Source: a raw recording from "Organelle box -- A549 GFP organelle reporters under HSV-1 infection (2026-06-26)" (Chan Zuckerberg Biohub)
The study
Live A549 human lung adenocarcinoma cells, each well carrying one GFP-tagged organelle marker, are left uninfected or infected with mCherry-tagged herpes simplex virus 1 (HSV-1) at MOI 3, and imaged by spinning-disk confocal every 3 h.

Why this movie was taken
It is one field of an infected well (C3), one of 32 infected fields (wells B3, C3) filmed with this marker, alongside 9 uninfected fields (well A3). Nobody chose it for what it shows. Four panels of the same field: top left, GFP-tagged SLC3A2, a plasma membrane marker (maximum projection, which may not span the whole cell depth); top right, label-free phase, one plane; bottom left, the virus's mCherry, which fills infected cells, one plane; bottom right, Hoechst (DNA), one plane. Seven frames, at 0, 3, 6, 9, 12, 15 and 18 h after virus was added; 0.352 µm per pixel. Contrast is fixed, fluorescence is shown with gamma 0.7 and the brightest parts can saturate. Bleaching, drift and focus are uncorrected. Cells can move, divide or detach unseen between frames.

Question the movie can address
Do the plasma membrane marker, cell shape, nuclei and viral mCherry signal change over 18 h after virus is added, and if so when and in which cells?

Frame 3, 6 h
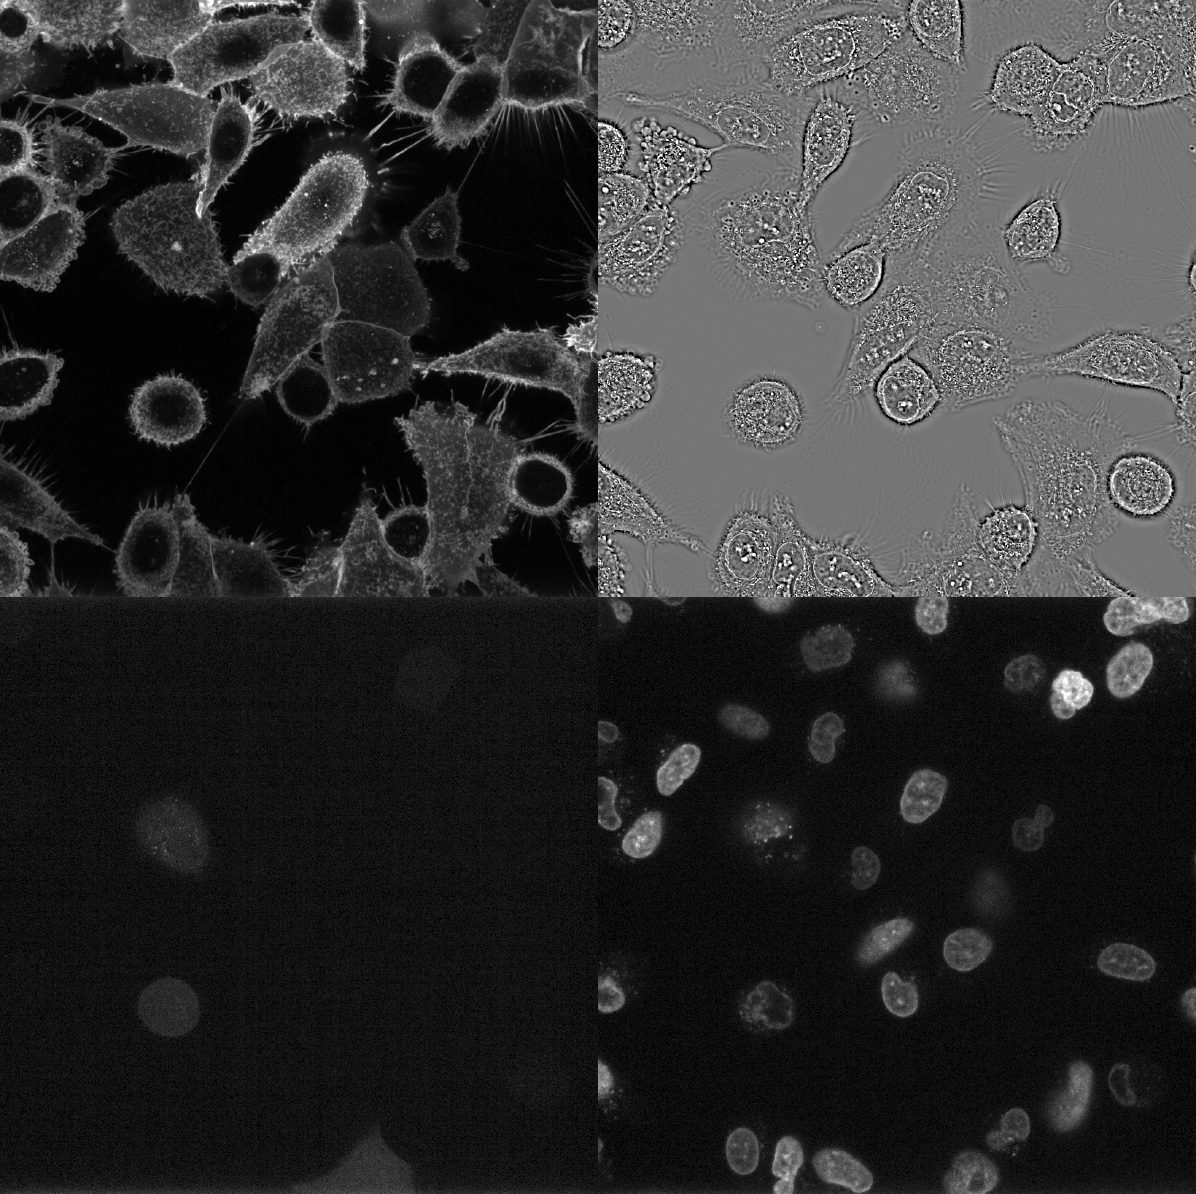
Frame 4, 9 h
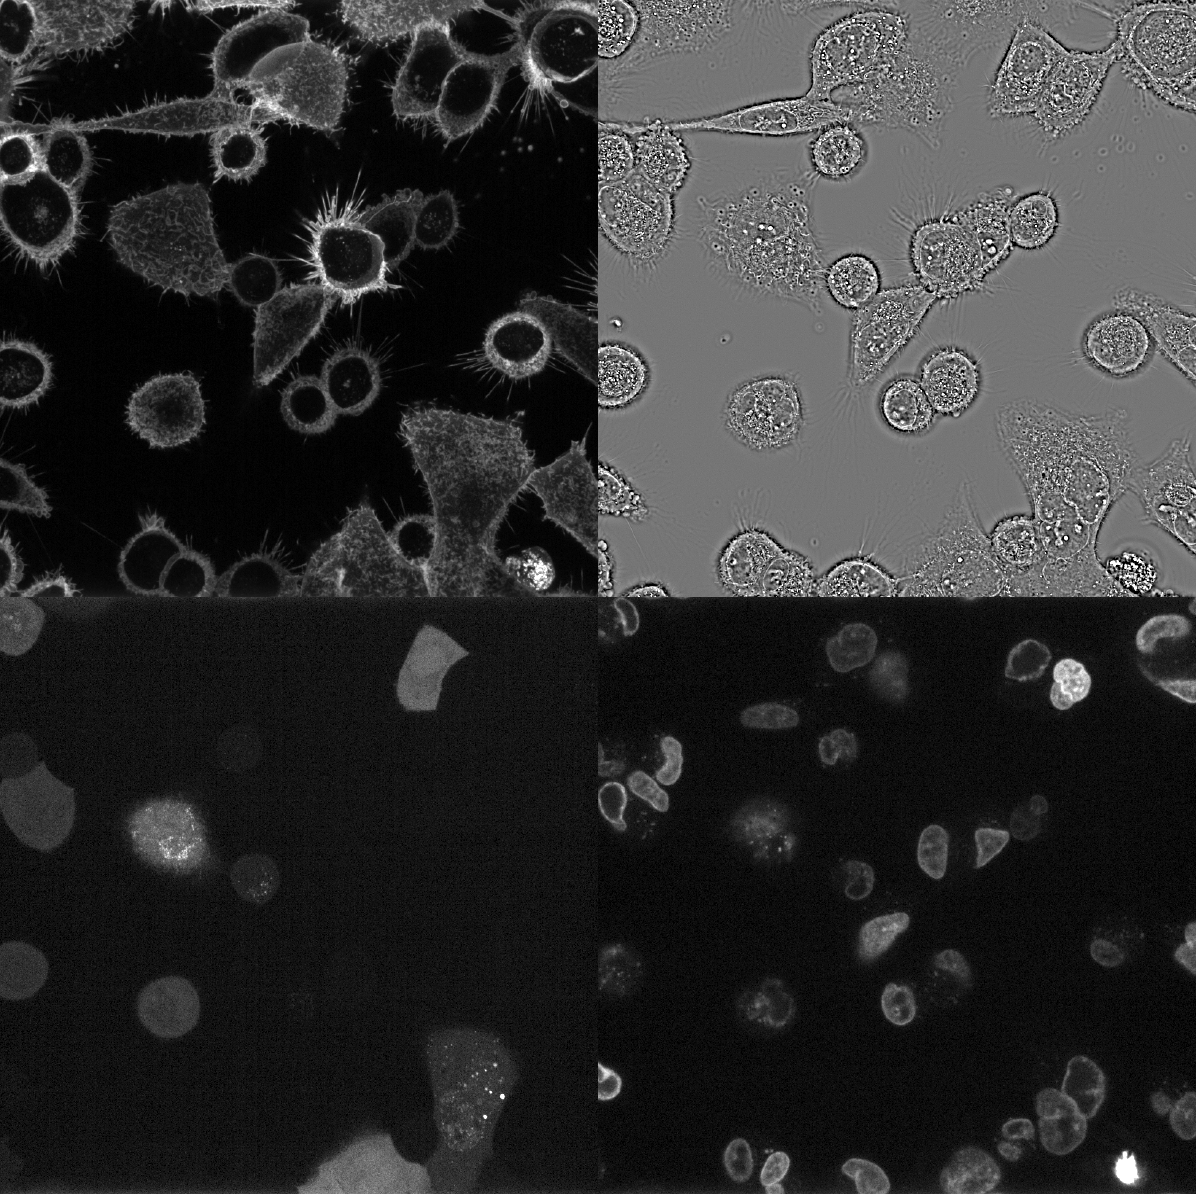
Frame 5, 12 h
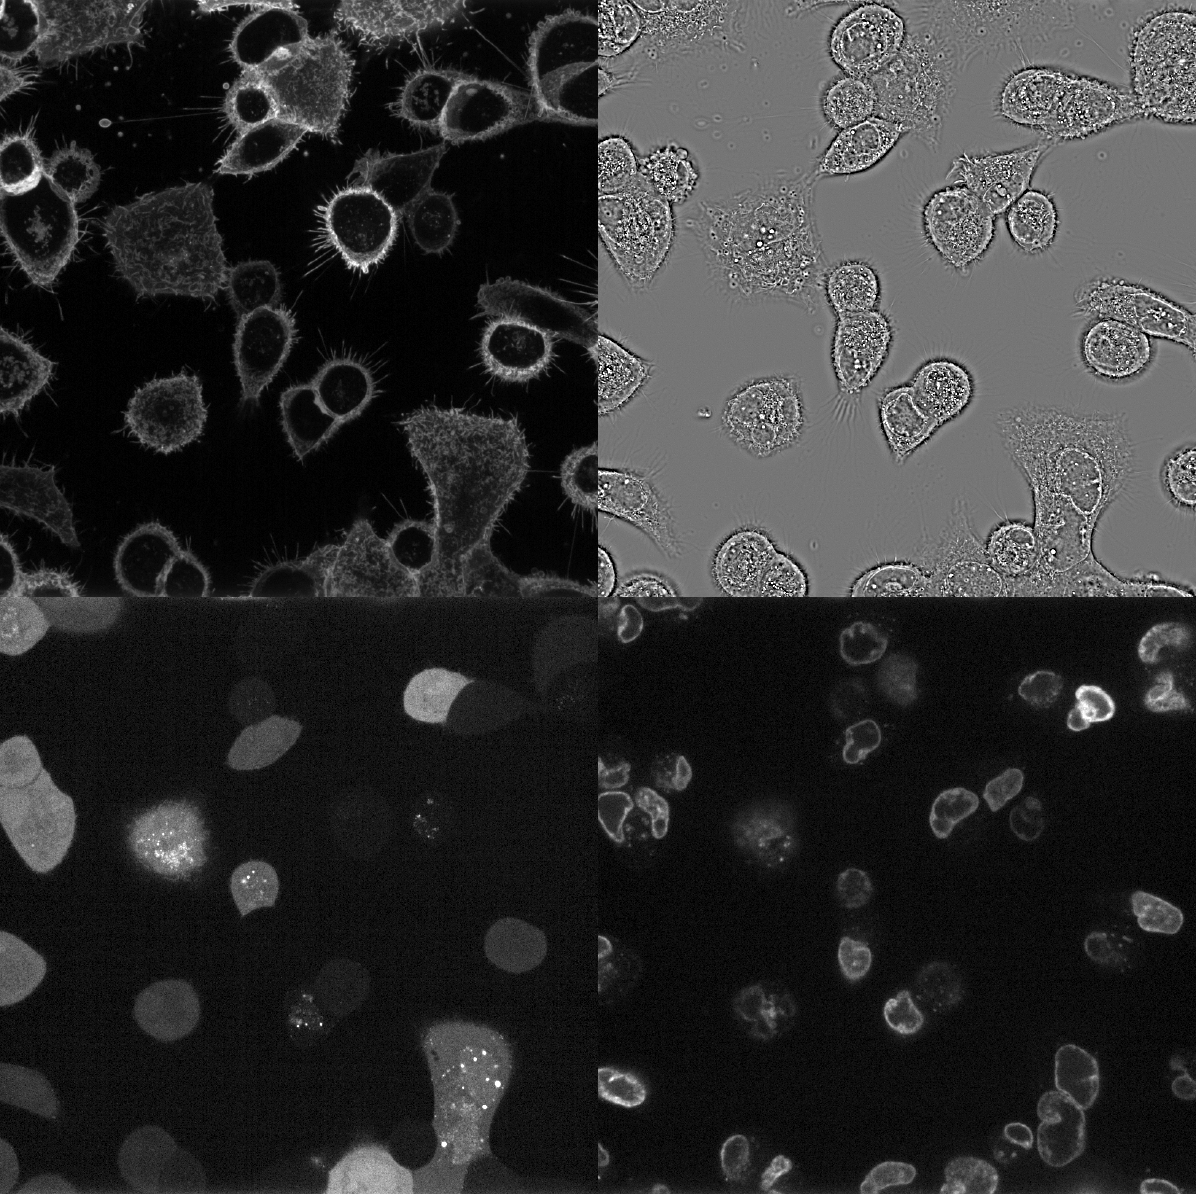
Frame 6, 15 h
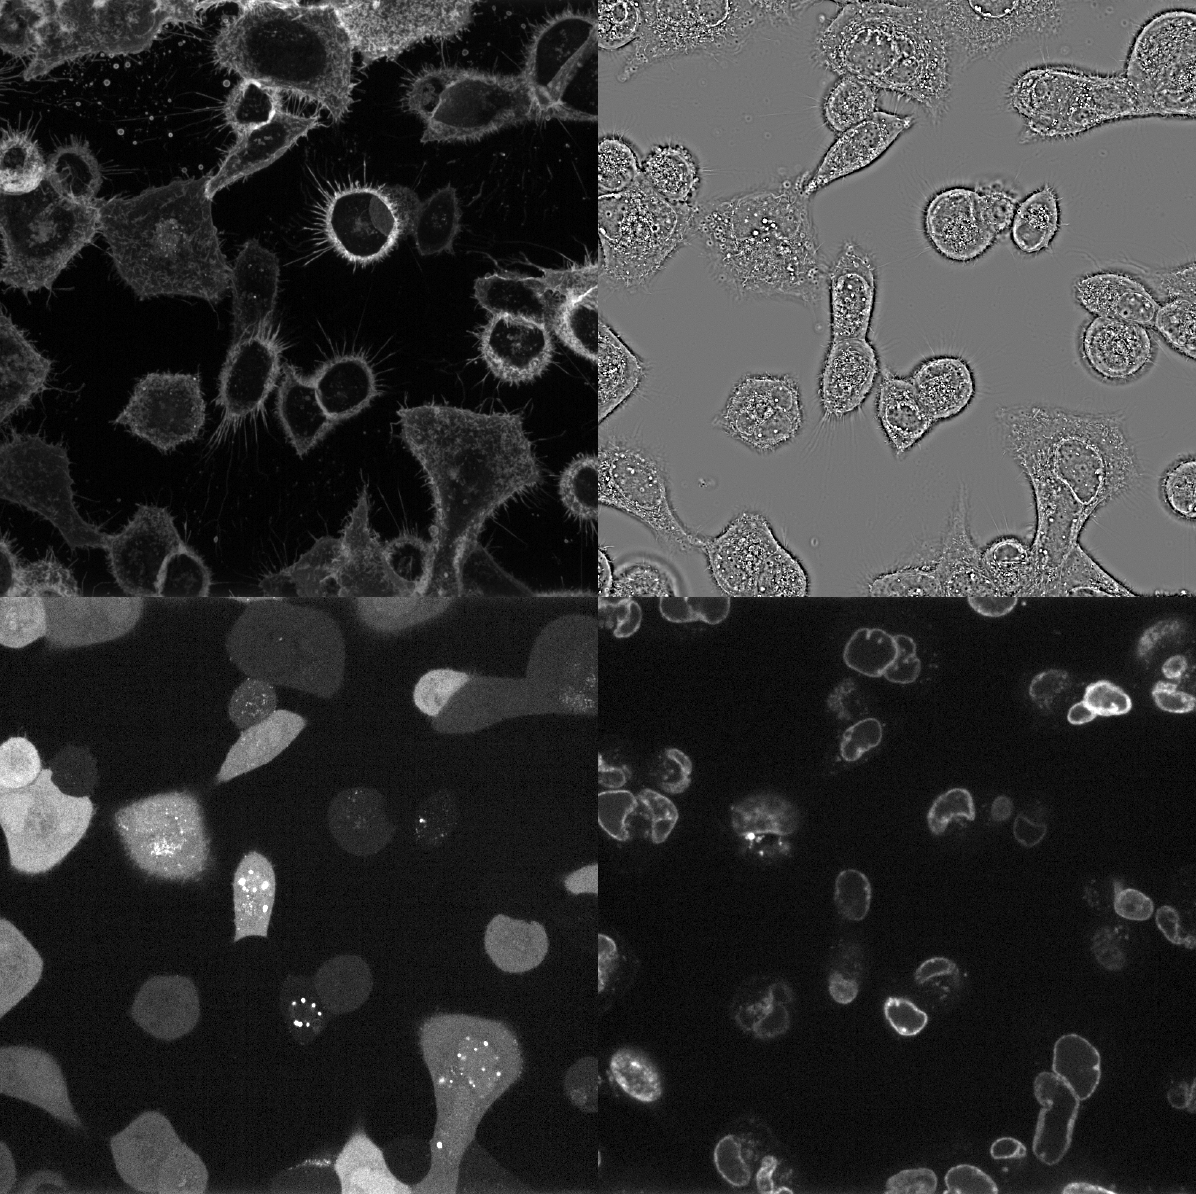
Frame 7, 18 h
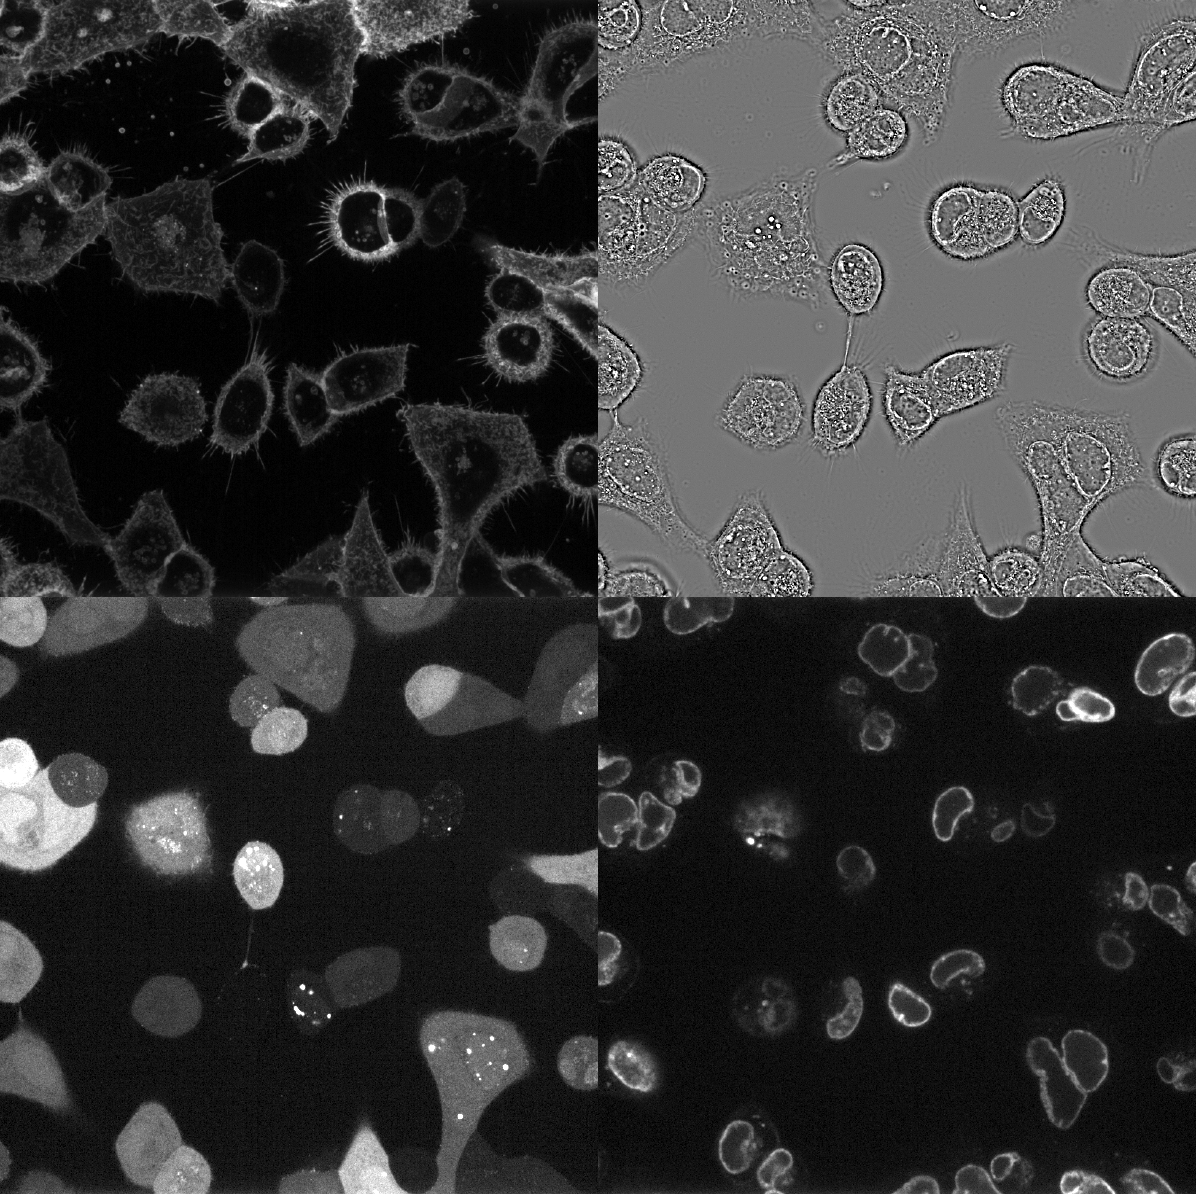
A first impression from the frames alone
Infected cells round, re-spread and in one case round again while reporter keeps rising. Frames show the cell near the top round at 9 h, pointed at 12 h, spindle-like at 15 h and balled up again at 18 h, while mCherry generally strengthens. Other rounded cells become angular or elongated from 12-15 h. Rounding in HSV-1 infection is usually treated as progressive cytopathic effect. Reversible shape in cells with continuing viral expression suggests that adhesion machinery is still usable, or that contractility fluctuates. The 3 h interval leaves cell identity partly dependent on position and nuclear shape.

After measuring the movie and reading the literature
A few herpes-infected cells round, stretch, round again
In lung cells infected with herpes simplex virus, two cells in one field balled up, stretched out and balled up again while their viral fluorescence kept climbing, so rounding is not one-way in every cell, although most rounded cells measured simply stayed round.

What could not be tested comes first: nothing here reports adhesion, actin or myosin, and 3 h gaps prevent continuous tracking. The cause of any shape reversal is therefore untested.

Herpes simplex virus 1 makes cultured cells round up, usually read as a step toward detachment. Two infected cells in this field did not follow that course. Near the top, a cell with a dented nucleus is a spindle at 6 h, a ball at 9 h, pointed at 12 h, a longer spindle at 15 h and a ball again at 18 h. Its aspect ratio runs 1.10, 1.88, 2.66, 1.32 from 9 to 18 h as mCherry climbs. A second cell runs 1.07, 1.10, 2.08, 1.38 while mCherry rises tenfold. A steadily round infected cell varies only between 1.02 and 1.06.

This is uncommon. Of 13 tracks that were round early, 2 showed a valid reversal, both in this field and both chosen beforehand by the first reader; the other three infected fields gave 0 of 8. Those fields do contain looser reversals seen by eye. An isolated C3_15 cell lengthens and then becomes perfectly round with rising mCherry, but it began oval; another isolated one goes from round to spread without rounding again. The reader's left-hand cell barely changes and its mCherry is flat. Covered area does not recover overall.

Identity is the main doubt for the first cell, since a neighbour rounds as it elongates; nuclear shape and the order of mCherry onset favour one cell throughout. Mitosis is unlikely: rounded cells in two uninfected fields mostly carry condensed chromosomes, whereas both cells here lack them and later gain a chromatin rim, 2.08 and 2.16 at 15 h against uninfected medians of 0.65-0.78. The first cell's rim was still 1.03 at its 9 h rounding, so that episode came early in its visible infection. GFP projection, phase and single-plane mCherry agree on shape, so projection or focus is not the source.

The best reading is that some rounded infected cells remain tethered and can change tension and footprint. Both full cycles involve cells touching neighbours, so passive pulling remains a strong rival. Nearest in print, live imaging found shape and volume oscillation with vaccinia but not volume oscillation with HSV, and HSV-1 pUL7-pUL51 helps infected cells keep focal adhesions. What is left as new is small: two HSV-1-infected cells cycling shape while their viral reporter rises.

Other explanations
1. Cells swapped position between frames. For: A's neighbour becomes round as A elongates. Against: nuclear dent and order of mCherry onset. About 12% for A; B is clearer because it is the bright one throughout.
2. Passive stretching by neighbours or fibres. For: A spans two cells at 15 h; B lies along its lower neighbour at 15 h and keeps a strand at 18 h. About 35% as main cause in A and B; it does not explain the isolated C3_15 cells, which are weaker cases of reversal.
3. Aborted infection in re-spreading cells. Against: mCherry rises about threefold in A (12-18 h) and tenfold in B (9-18 h). About 5%.
4. Mitotic rounding. For: uninfected cells do round, with metaphase or anaphase chromosomes. Against: A and B have no condensed chromosomes when round and gain a chromatin rim later. About 4%.
5. Early handling or virus-entry stress: A's 9 h rounding precedes clear chromatin change. About 10%, untested; the uninfected fields do not show widespread rounding.
6. Focus or mask artefact. It produced several false hits but not A or B, where three channels agree. About 3%.
7. Active virus-driven re-adhesion, e.g. via pUL7-pUL51. Untested, about 8%.
Rivals overlap; these are not exclusive shares.

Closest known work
PMC6249643 (opened), nearest: live holo-tomography of HSV-1-, vaccinia- and rhinovirus-infected HeLa cells. It reports volume oscillation for vaccinia but not HSV, HSV CPE from 8-10 h, and cites vaccinia rounding early and flattening late. Same: live CPE, and reversible shape is known for a virus. Differs: no HSV reversal in the passages read; volume is not footprint. Left as new: two single HSV-1 cells cycling shape while the reporter rises.
PMC5215335 (opened): pUL7-pUL51 localises to focal adhesions and deletion mutants round faster. Same: wild-type infected cells retain adhesions. Differs: no single-cell re-spreading in the passages read.
PMC10317221 (opened): wild-type HSV-1 rounds fibroblasts; a VP22 deletion separates CPE from virus output. No reversal in the passages read.
PMC10165398 (opened): uninfected interphase cells round after partial de-adhesion, leave retraction fibres and can re-spread. No virus.
PMC5425256 (abstract only): vaccinia F11 drives RhoC-ROCK contraction.
PMC6570482 (abstract only): live single-cell HSV-1 heterogeneity; the abstract does not mention shape.

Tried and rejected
Prevalence: A and B were chosen by the first reader and the count leaned on linked mCherry masks from 9 h on, which miss dim, touching or fast-moving cells (A's 9 h value was added by hand; the second C3_15 cell was not linked). So 2 of 13 is a rough figure, not a rate.
Population recovery: phase-covered area in the main field falls from 0.80 to 0.49 at 12 h and is only 0.53 at 18 h; it rises slightly in C3_15 (0.36 to 0.40, 9-18 h) and from 6 h in B3_14 (0.45 to 0.52), and is flat in B3_2 from 12 h. GFP area shows no sustained recovery. No population re-spreading is claimed.
Rejected: the left-hand cell as a re-spreading cell with rising reporter; the earlier idea that C3_15 gives a clean repeat of the full cycle, since that cell starts oval.
Could the processing have made it? The mCherry outline comes from one plane, so changing height could alter apparent area; AR changes in A and B are also seen in GFP projection and phase. Gamma and fixed contrast affect intensity, not these shapes. The projection can hide thin lamellae. Frame gaps could still conceal a swap. The rim ratio depends on focus, so it is supporting evidence only.
Two of six uninfected movies were opened; fields of a well are not independent.

